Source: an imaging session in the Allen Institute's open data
# Two distant synapses keep the same time: spontaneous input to dendrites in superficial visual cortex

About 70 µm below the surface of a mouse's primary visual cortex, two spots on separate stretches of dendrite received glutamate at nearly the same instants for nine minutes. They lay 29 µm apart, yet they resembled each other about as closely as the nearest neighbours on one branch did. The simplest explanation is that one axon supplied both.

On a third stretch, a spine stayed almost silent for four fifths of the recording. It then produced some of the largest signals in the field, in two episodes during which a few other inputs also grew busier. By the experimenter's account, nothing was being shown to the mouse. Even so, the excitation reaching these dendrites had structure over tens of milliseconds, over a quarter of a second and over a minute.

## The system and the experiment

A cortical neuron collects thousands of excitatory synapses on its dendrites. At each one, a spike in the incoming axon has some chance of releasing glutamate. The depth studied here lies in layer 1 or near its border with layer 2. It is known from other work as a meeting place for local axons, feedback from other cortical areas and fibres from the thalamus. Their combined effect on a dendrite depends on which of them are active together and how close together they land.

The dendrites carried iGluSnFR4f, a protein that brightens in green when it binds glutamate. It reports what arrives at a synapse, rather than what the receiving cell does in reply. In published measurements in living mice, its response to one spike rises in under 2 ms and decays with a time constant of about 26 ms (Nature Methods, 2025, PMC12904790).

The animal was a 15-week-old wild-type male, head-fixed on a running disc and presumably awake. A fast two-photon microscope followed short pieces of dendrite at depths of 70 and 97 µm, roughly 100 to 200 times a second. It also watched bright reference objects nearby, to follow the brain as it moved. The upper plane gave 492 seconds of usable recording and the lower 527. The type of the labelled cells was not recorded, and the pieces cannot be traced to their cell bodies. They may belong to one neuron or to several.

The experimenter noted that no stimulus was running. Logs of a twice-repeated movie and of the running disc accompany the recording, but their scanner timing does not match it, and they appear to come from another stretch of time. The dendrites bear this out: their activity did not repeat at the movie's five-minute interval (correlation 0.005, with a chance spread of 0.007). I therefore treat everything as spontaneous. Small movements of the brain are the only guide to behaviour.

A red sensor, VADER, was intended to report membrane voltage. At the most active sites, red light followed the green at 8 to 12% of its size, as leakage between colours would. This session therefore speaks only about input.

## Glutamate arrives in bursts that far outlast a single release

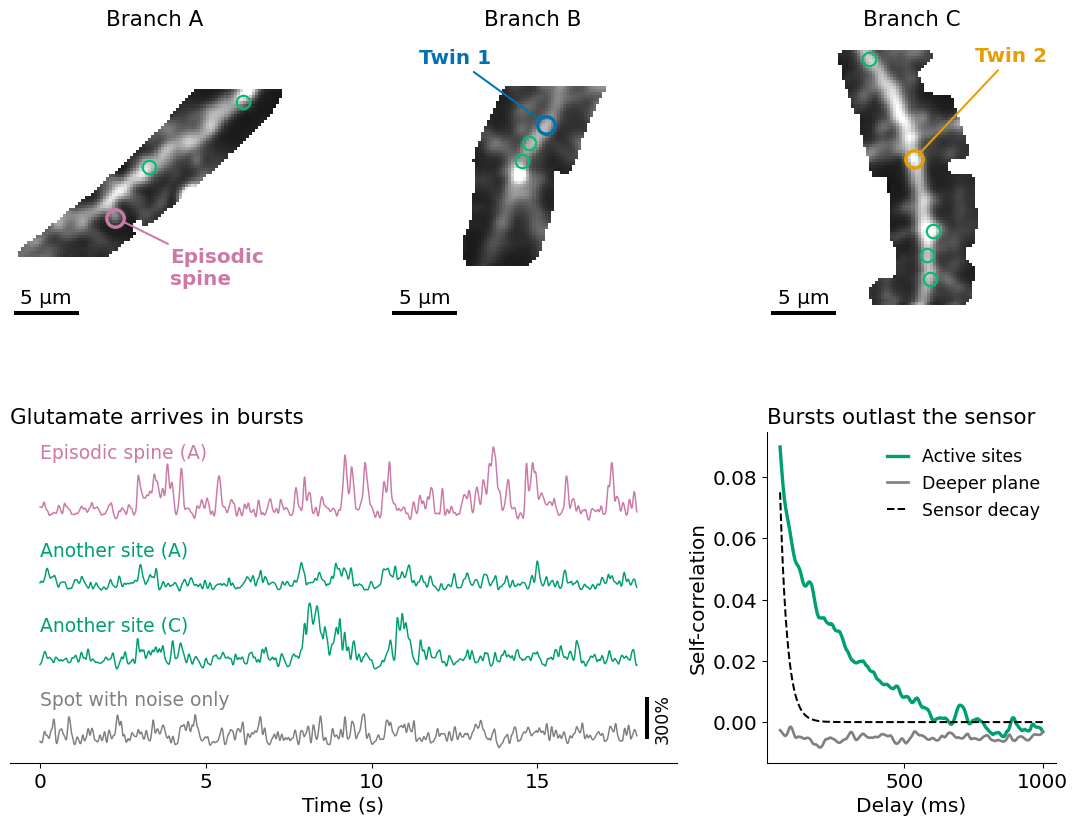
Eleven of 16 candidate spots in the upper plane showed sustained fluctuations beyond photon noise in both halves of the recording. The other five were dim and lay away from the dendritic shafts. The eleven lay on three pieces of dendrite, called branches A, B and C here. I call them sites, because one spot may collect light from more than one synapse. Ten overlay the shaft, where a spine pointing up or down would also appear. One sat beside the shaft and was probably a spine.

Once glutamate rose at a site, it tended to stay high. Beyond the first 50 ms, the signal's resemblance to its own past faded with a time constant of about 240 ms (95% interval 210 to 290 ms). Individual sites ranged from about 160 to 410 ms. That is roughly nine times slower than the sensor's published decay, and allowing for brain motion barely changed it.

The largest bursts came two to five times a minute at each site. Averaged over a fifth of a second, they typically added about 140% to the resting brightness. These counts are rough. Noise alone could supply about a third of them, and smaller releases went uncounted, so they are not firing rates.

The probable mechanism lies in the sending neurons. If they fire in clusters of spikes, each release refreshes the sensor before the previous signal has gone. Slow clearance of glutamate could also stretch the signal, but the next finding shows that these same sites can carry much faster changes.

## Two sites on separate branches behave as if they share an axon

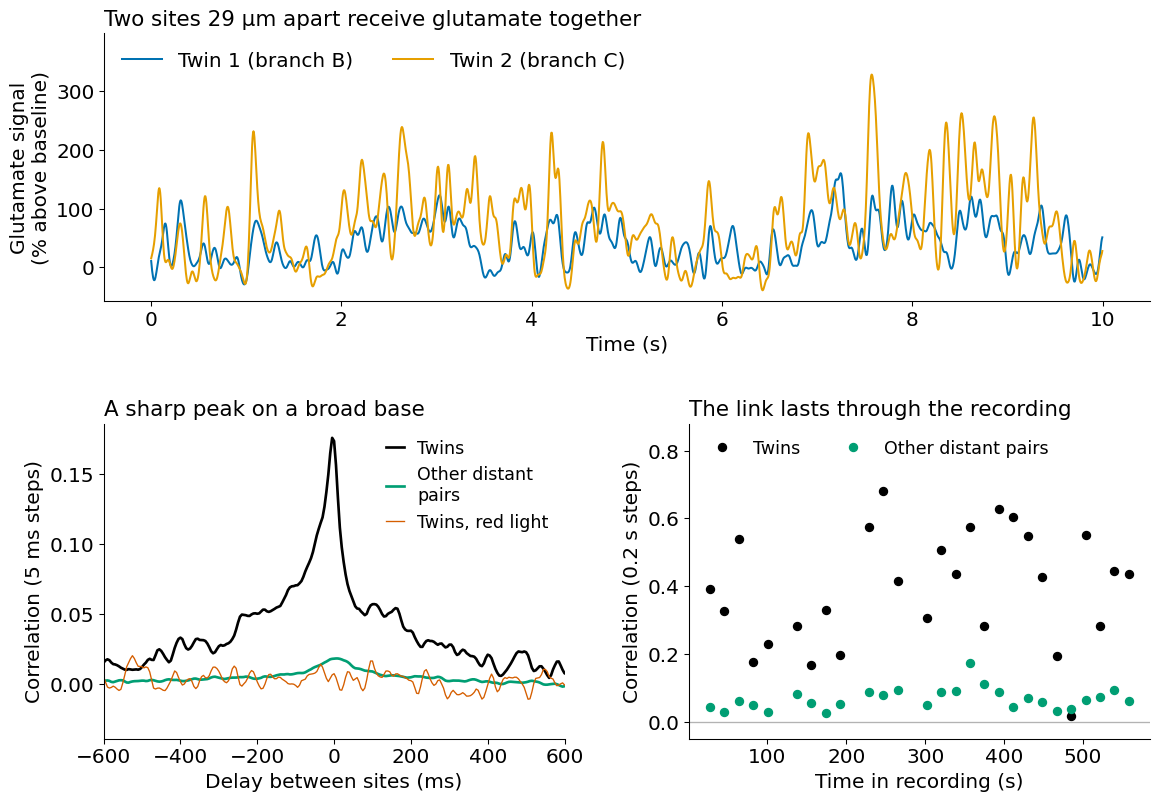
One site on branch B and one on branch C, the twins, rose and fell together. Their correlation was 0.43, on a scale where zero is unrelated and one is identical, measured in steps of a fifth of a second. Other pairs on different branches averaged 0.07. The twins had the highest correlation of all 120 pairs of spots in the first half of the recording (0.41) and again in the second (0.47). Sliding one record against the other in time never gave more than about 0.07. Photon noise dilutes all these values. With it discounted, the twins' slow fluctuations correlated at about 0.8, against about 0.16 for a typical distant pair and 0.9 for the two closest neighbours.

Their timing is more telling. On top of the broad similarity expected from shared bursts stood a sharp peak, about 38 ms wide at half height. Its tip lay within 3 ms of simultaneity, closer than the scanning can resolve. Two sensors with a 26 ms decay, struck at the same instant, would give a peak about 36 ms wide. The twins were thus about as synchronous as this sensor can show. The sharp peak appeared in 26 of 27 separate 18-second stretches and stood clear of noise in 23. Its flanks were lopsided, because the signal at twin 1 tended to linger after that at twin 2. Other distant pairs had, on average, a peak one tenth as high and about twice as wide.

Movement does not explain the link. The correlation was 0.44 during the stillest half of the recording, and 0.41 after allowing for motion and for the brightness of a reference object. Red light from the same two spots, a dimmer and so weaker check, correlated at only 0.03. Nor were the two branches flashing as wholes. Twin 1 correlated at only 0.05 with a site about 6 µm along the branch from twin 2.

A single axon with a terminal at each site would produce this pattern. Each spike would reach both almost at once, and each terminal would then release or fail on its own. Anatomy makes this plausible. In an electron-microscope reconstruction of layer 2/3 in mouse visual cortex, about 11% of connected pyramidal cell pairs were joined by more than one synapse. The two synapses of a double connection lay a median of 46.5 µm apart (eLife, 2022, PMC9704804).

The shared axon remains an inference, since no axon was traced. Two neurons firing in very tight synchrony would look the same. If the branches belong to different cells, a shared axon would be distributing one input to two targets.

## The twins keep their timing while their apparent balance changes

The twins were not copies of each other. During a 37-second surge that it never repeated, the slow fluctuations of twin 1 amounted to 37% of its resting brightness, and those of twin 2 to 22%. In another busy period, under three minutes later, the figures were 17% and 27%. The balance had shifted almost threefold, yet the correlation was essentially the same, 0.62 and then 0.61. I picked these periods because they differed, so they show an extreme case.

Two terminals of one axon might adjust their release separately, which would preserve timing while changing strength. That is a guess, and a duller explanation has some support. Twin 1 was about 20% brighter at rest in the first period, and twin 2 about 10% dimmer, as if a small change of focus had favoured each in turn. The link itself vanished for only one 18-second stretch, in which both twins were nearly silent. The shared timing is much better established than any change in synaptic strength.

## Neighbours resemble each other over only a few micrometres

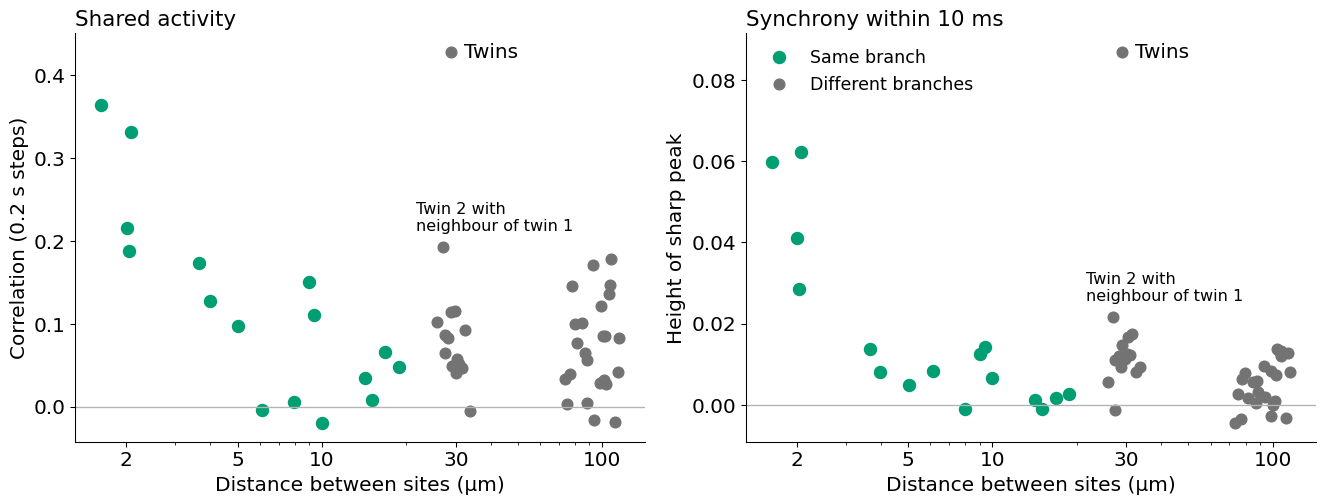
The four pairs of sites about 2 µm apart correlated at 0.27 on average. Two pairs about 4 µm apart reached 0.15. Ten pairs on the same branch, 5 to 19 µm apart, averaged 0.05, no more than sites on different branches. Sharp synchrony faded faster still, falling to about a quarter between 2 and 4 µm. Beyond a few micrometres, sharing a branch gave two inputs no detectable extra similarity.

Other work has found clusters of synapses that are active together. In mouse visual cortex before eye opening, such domains span about 20 µm (eLife, 2024, PMC11239177). These adult branches showed nothing on that scale, although eleven sites are too few to exclude it, and that study measured calcium in the receiving dendrite.

Even the similarity at 2 µm need not mean that like-minded axons settle side by side. Close neighbours shared a sharp peak like that of the twins, though lower, and a weaker version appeared in red light. Optical blur and the local spread of glutamate could let two adjacent sites see one release. That is the more economical reading, and it implies that the eleven sites may represent somewhat fewer independent inputs. Neither blur nor spread can bridge the 29 µm between the twins.

## One spine switches on for episodes, and a few other inputs rise with it

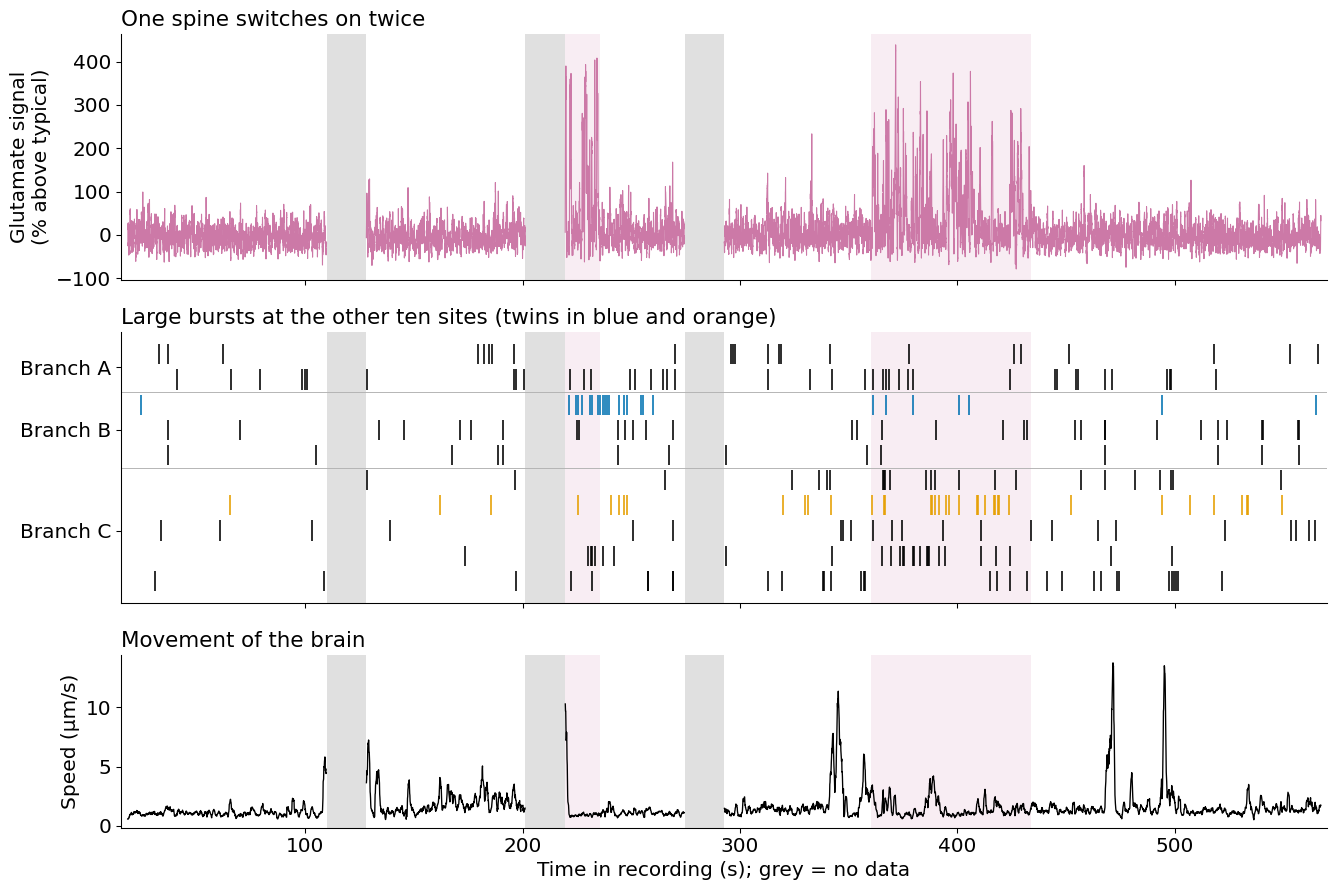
The spine on branch A produced 43 large bursts. Of these, 42 fell within two episodes that together occupied 18% of the recording. The first lasted at least 16 seconds and was already under way when a gap in the data ended. The second lasted about 73 seconds. During the episodes the spine burst about 28 times a minute, typically adding 270% to its resting brightness. In the remaining 400 seconds it produced one such burst. A recording of the first three minutes alone would have classed this synapse as nearly silent.

A spine drifting into focus could mimic this. The second episode did begin and end near shifts of up to 1 µm in estimated depth, and a reference object dimmed by 4% as it ended. However, the brain spent 126 seconds outside the episodes at closely matching positions, both sideways and in estimated depth. In those seconds the spine never exceeded two and a half times its resting brightness, a level it exceeded for a quarter of the time during episodes. The spine also fell quiet again after each episode, which argues against steady drift or bleaching.

The episodes reached beyond this one synapse. The other ten sites together burst 2.3 times as often during them, at 6.4 against 2.8 bursts per site per minute. About 1% of time-shifted comparisons gave so large an excess. Against periods with matching brain position, the rise was smaller, 1.8-fold. About four fifths of the excess came from three sites: the twins, which may be a single input, and a site on branch C that had 20 of its 27 bursts within the episodes. The remaining seven rose only 1.3-fold, within the range of chance.

With the twins, the spine shared busy periods without sharing individual bursts. Its moment-to-moment correlation with either was 0.03 or less. Three other sites did follow it loosely during the episodes, at about 0.2, or a little over 0.1 after allowing for motion and brightness. One lay 5 µm away on its own branch, and two lay about 100 µm away on branch C. This suggests a slow change of state that makes certain sending neurons more excitable, while leaving each largely free to choose its own moments.

Arousal is one candidate. Cholinergic axons in cortex are known to stay active through long pupil dilations, such as those that accompany running (Nature Communications, 2016, PMC5105162). With no pupil record and only two episodes, that cause is a guess.

## Movement changes the average input little

The brain was moving when the first episode came into view, and the second began a few seconds after a bout of movement, which fits the arousal idea. Against it, the two fastest movements of the recording started no episode at the spine, and much of its bursting took place while the brain was still.

During the most agitated tenth of the recording, the eleven sites brightened on average by only 3.5% of their resting level, relative to the surrounding few seconds. During the most agitated twentieth, the change was 0.6%. Relative to the surrounding minute, the rise in the most agitated tenth was 5 to 7%, but inactive spots brightened about as much, so it need not reflect synaptic release. One site on branch C rose by 14% during movement (p = 0.001), but its rise was not reliable for the strongest movements alone. No site was reliably suppressed, although a fall in sparse input would be hard to see in such dim signals.

One event stood apart. Just over a second after one of the two fastest movements, two sites 107 µm apart, on branches A and C, brightened together. For four seconds they averaged 1.8 and 2.8 times their usual level, the strongest sustained signal either produced. The twins, the spine and the reference object did not join in, and the other fast movement had no such sequel.

Movement alone was therefore not enough to open an episode, although particular inputs may surge in its wake. Brain motion is a poor stand-in for running, so this result says little about how locomotion affects these synapses.

## A faint common signal spans the field

Sites on different branches were weakly alike, and distance made no difference. Leaving aside the twin link, their correlation was 0.07 at about 30 µm and 0.07 at 70 to 115 µm. Widespread swings in cortical firing would give such a flat floor, but so would an optical disturbance. The red light of a reference object followed the average of the sites with a correlation of 0.31, and allowing for that object and for motion lowered the floor to 0.05.

However, the object trailed the sites by about 30 ms, whereas a simple optical disturbance would strike both at once. The microscope's running estimate of focus also trailed them, by about 20 ms, so it may have been reacting to the glutamate flashes themselves. Most of the floor is therefore probably shared input, and the size of any optical part remains open.

In the plane 27 µm deeper, none of 18 candidate spots showed sustained activity, and only ten of them lay on the sampled dendrites. Those ten were about 1.7 times noisier relative to their brightness, and the candidates may have missed the real synapses. Their silence is therefore not evidence that input falls off with depth. The summed green light of the deeper dendrites did follow the upper sites weakly (0.15), but so did green light from reference objects beside them (0.14 and 0.18). Diffuse glutamate and optical effects cannot be separated there.

## What these dendrites hear

In this one mouse, spontaneous excitation consisted mostly of separate streams. Most sites received their own bursts, lasting a few hundred milliseconds, over a faint common background. Distance predicted similarity only across a few micrometres, yet one of the strongest partnerships in the field joined two different branches. Over tens of seconds the mix of active inputs changed, and one synapse went from near silence to intense activity and back.

These are observations on eleven of the brightest, most active sites, including one twin pair and one episodic spine. They show that such arrangements occur, and leave open how common they are.

